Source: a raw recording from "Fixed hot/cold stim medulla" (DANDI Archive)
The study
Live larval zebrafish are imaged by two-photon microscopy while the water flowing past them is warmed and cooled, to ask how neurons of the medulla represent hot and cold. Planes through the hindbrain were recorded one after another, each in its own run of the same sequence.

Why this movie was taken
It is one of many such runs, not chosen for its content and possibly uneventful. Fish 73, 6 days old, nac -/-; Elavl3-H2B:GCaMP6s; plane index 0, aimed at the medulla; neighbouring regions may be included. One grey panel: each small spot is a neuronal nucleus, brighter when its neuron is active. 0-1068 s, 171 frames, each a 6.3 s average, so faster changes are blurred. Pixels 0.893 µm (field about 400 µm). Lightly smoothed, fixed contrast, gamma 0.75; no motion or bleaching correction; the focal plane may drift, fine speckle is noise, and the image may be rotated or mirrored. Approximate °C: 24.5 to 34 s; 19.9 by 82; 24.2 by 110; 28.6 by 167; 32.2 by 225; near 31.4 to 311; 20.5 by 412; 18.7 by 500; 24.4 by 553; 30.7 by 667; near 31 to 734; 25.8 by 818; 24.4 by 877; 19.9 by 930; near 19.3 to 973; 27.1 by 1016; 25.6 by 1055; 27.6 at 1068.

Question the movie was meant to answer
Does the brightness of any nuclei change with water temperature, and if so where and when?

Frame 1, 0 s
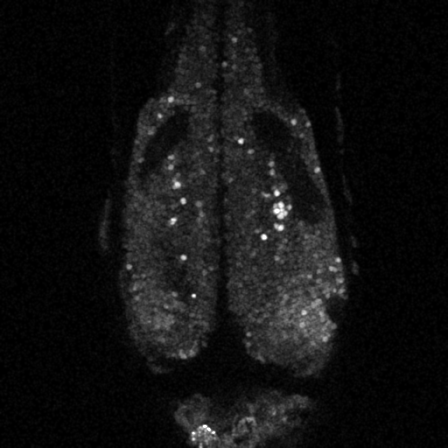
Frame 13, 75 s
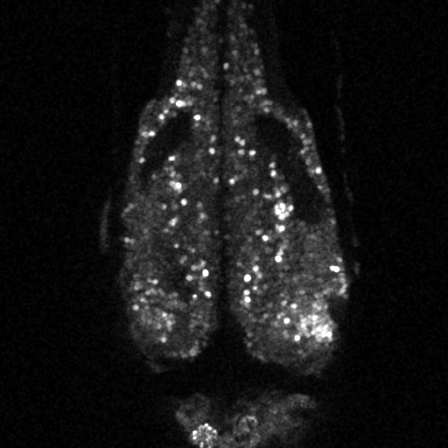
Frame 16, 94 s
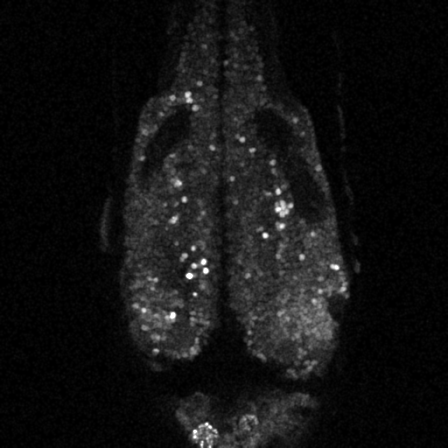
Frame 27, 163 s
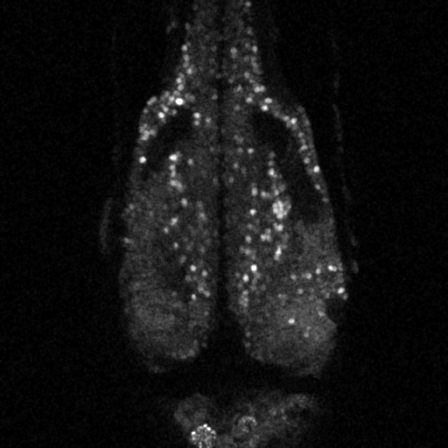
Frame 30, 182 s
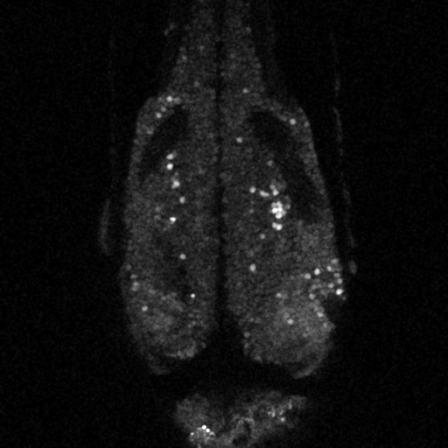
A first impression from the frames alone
A single neuron behaves like an inverted thermometer: tonic at baseline and in cold, suppressed by heat. The notes call this a cooling cell, but across the whole movie the pattern looks broader. The nucleus is already bright at 0-151 s, before and after the first cooling. It is dim in hot water (182, 239, 251, 697-704 s), recovers as water cools (333-371, 792-842 s), stays bright through the cold and the holds near 24-25 °C (578-635 s), and dims again by 653-704 s and at 1068 s. It tracks slow temperature over both heatings and does not need cooling. Heat-driven inhibition of a tonically active neuron, or loss of tonic cool drive, would explain this. The notes looked for heat-excited cells and could miss heat-off cells. Neighbours do not share the time course: the tight cluster is bright in heat and dims in prolonged cold.

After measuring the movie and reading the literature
An always-on hindbrain neuron dims in heat
One hindbrain neuron in a larval fish stays bright in mild and cold water and dims in both hot periods, but its brightness also differs between warming and cooling, so it does not simply read out temperature.

The nucleus is isolated, just medial to the tight cluster, and already bright in 24.5 °C water. After in-plane registration and peak tracking its brightness falls from about 0.7 to 0.39 and 0.47 in the two hot holds (2 of 2), and returns as the water cools. None of 142 circular shifts of the temperature trace matches its correlation of -0.68. Surrounding dim tissue in hot frames matches baseline at 0.90, the spot keeps nearly its shape, and one bright neighbour does not dim, although another does. Heat-linked dimming is therefore probably real. No structural marker exists, so a focal shift confined to this nucleus is not fully excluded.

The reading as a plain inverted thermometer is weaker. At 27-29.5 °C in well-focused frames it is 0.42 while warming (5 frames) and 0.68 while cooling (11). It is lowest, 0.21, at a steady 28.7 °C just after a ramp, below its level at 31 °C. These are few frames from one cell. A model with heat level and warming rate predicts held-out blocks better than level alone (0.59 against 0.43), but level alone with temperature advanced by 27 s does as well (0.58). A shared clock error is unlikely, because 45 temperature-negative nuclei lead by a median of only 6 s and this cell by 25 s, but the form of the code is unsettled.

I first thought the cell pauses whenever water warms, even from cold. The check went against this: 12 of 20 tonic nuclei show a comparable drop, the target ranks only 10th, two of three dips fall in poorly focused frames, and the difference shrinks to 0.71 against 0.80 in clean ones.

Could processing have produced the result? The contrast limit clips the spot in 86 of 171 frames, mostly when bright. This flattens the plateau, making it look more tonic, and hides any baseline-to-cold difference, but it would understate the hot dimming. Averaging over 6.3 s blends movement blur into single-frame dips and hides fast firing; it cannot create dimming lasting a minute. A single plane without correction leaves axial drift.

It is not unique. All 5 other movies, from 2 fish, contain 2-10 tonic nuclei that dim in heat and stay bright in cold, against 0.1-0.3 expected by shifting; the rule was tuned on this cell. Many are brighter in cold than at baseline and grade into cool-excited cells, which a zebrafish study already describes in hind- and midbrain. No source paper was found. This is a likely new example of a known kind. Inhibition versus loss of cool drive is untested.

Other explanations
1. Absolute temperature alone (inverted thermometer), with a timing offset between the recorded trace and the skin. FOR: advancing temperature 27 s gives CV R2 0.58 against 0.59 for level plus rate; monotone fit 0.67. AGAINST: as a common recording offset it should shift all cool-preferring nuclei, but their median lead is 6 s and only 5 of 45 lead by 24 s; a monotone level code cannot make 28.7 °C lower than 31 °C. About 0.3.
2. Focal shift or sliding. FOR: late warming dips coincide with poor texture (0.51 at 527-541 s, 0.44 at 992-1005 s) and most tonic nuclei drop too; single-frame dips such as 251, 653 and 998 s coincide with movement. AGAINST as cause of hot dimming: displacement plus texture explain R2 0.12, texture 0.90, neighbour unaffected. However, displacement lagged by more than 72 s also correlates at -0.79; displacement itself follows temperature late, so this would need brightness to lead the movement. About 0.1 for hot dimming; about 0.6 as main cause of the 502-540 and 973-1005 s dips.
3. Rise after movement events in heat (7 of 9 events). AGAINST: p 0.015 by shift but 0.091 temperature-matched; 33 nuclei score higher; control [224,279] rises in 8 of 9. No tail record. Not established.
4. Direct thermal effect on the indicator. AGAINST: [224,279] does not dim. Cannot be excluded as a small part, since [207,275] also dims. Below 0.1 as main cause.
5. Bleaching: brightness recovers to 0.80 at 559 s and 0.76 in cold 3. Excluded as main cause.

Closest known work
Nearest opened: PMC10310322 (eLife 2023; passages read). Same: larval zebrafish, nuclear calcium indicator, temperature stimulus. Its text describes cluster 12, 'excited by colder temperatures' with exclusively negative coefficients, mainly in hind- and midbrain, and cluster 3, heating rate, almost exclusively hindbrain. It points to Figure 7B-C (not seen). Differs: the passages read show no tonically active cell followed over slow 19-32 °C ramps. Left as new: one example of a cell high at baseline and reduced in heat, with a direction-dependent warm range.
PMC9946826 (passages read): mouse cortical cool cells, transient versus sustained; different species and area.
PMC12151342 (passages read): zebrafish mixed thermosensory-motor neurons; no such cell in the passages found.
PMC4843090 (abstract only; not opened): insect thermoreceptors excited by cooling and inhibited by warming; peripheral receptors.
PMC5985529: could not be opened; not used.

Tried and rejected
My first reading, a warming-triggered pause from cold water, was withdrawn after a check (non-specific; weak in clean frames; two of three dips in poorly focused frames). The first movie screen (hot below 0.7 of base) missed the known target, so it was not a valid null. It was relaxed to 0.75 with medians, tuned on the target. With the same rule 0-2 tonic nuclei per movie were brighter in heat. In the target movie itself the count of 2 is only borderline against circular shift (fraction 0.04, null maximum 2), and the null maximum reached 8 in one other movie. A stricter class with the warming dip was found in only 2 of 5 other movies, 1 nucleus each. Burst index: r 0.10. Red-marker and repeat-run tests: cannot be run on these data. Temperatures for planes 2 and 3 were approximated by the plane 13 schedule (within about 1 °C and 20 s).

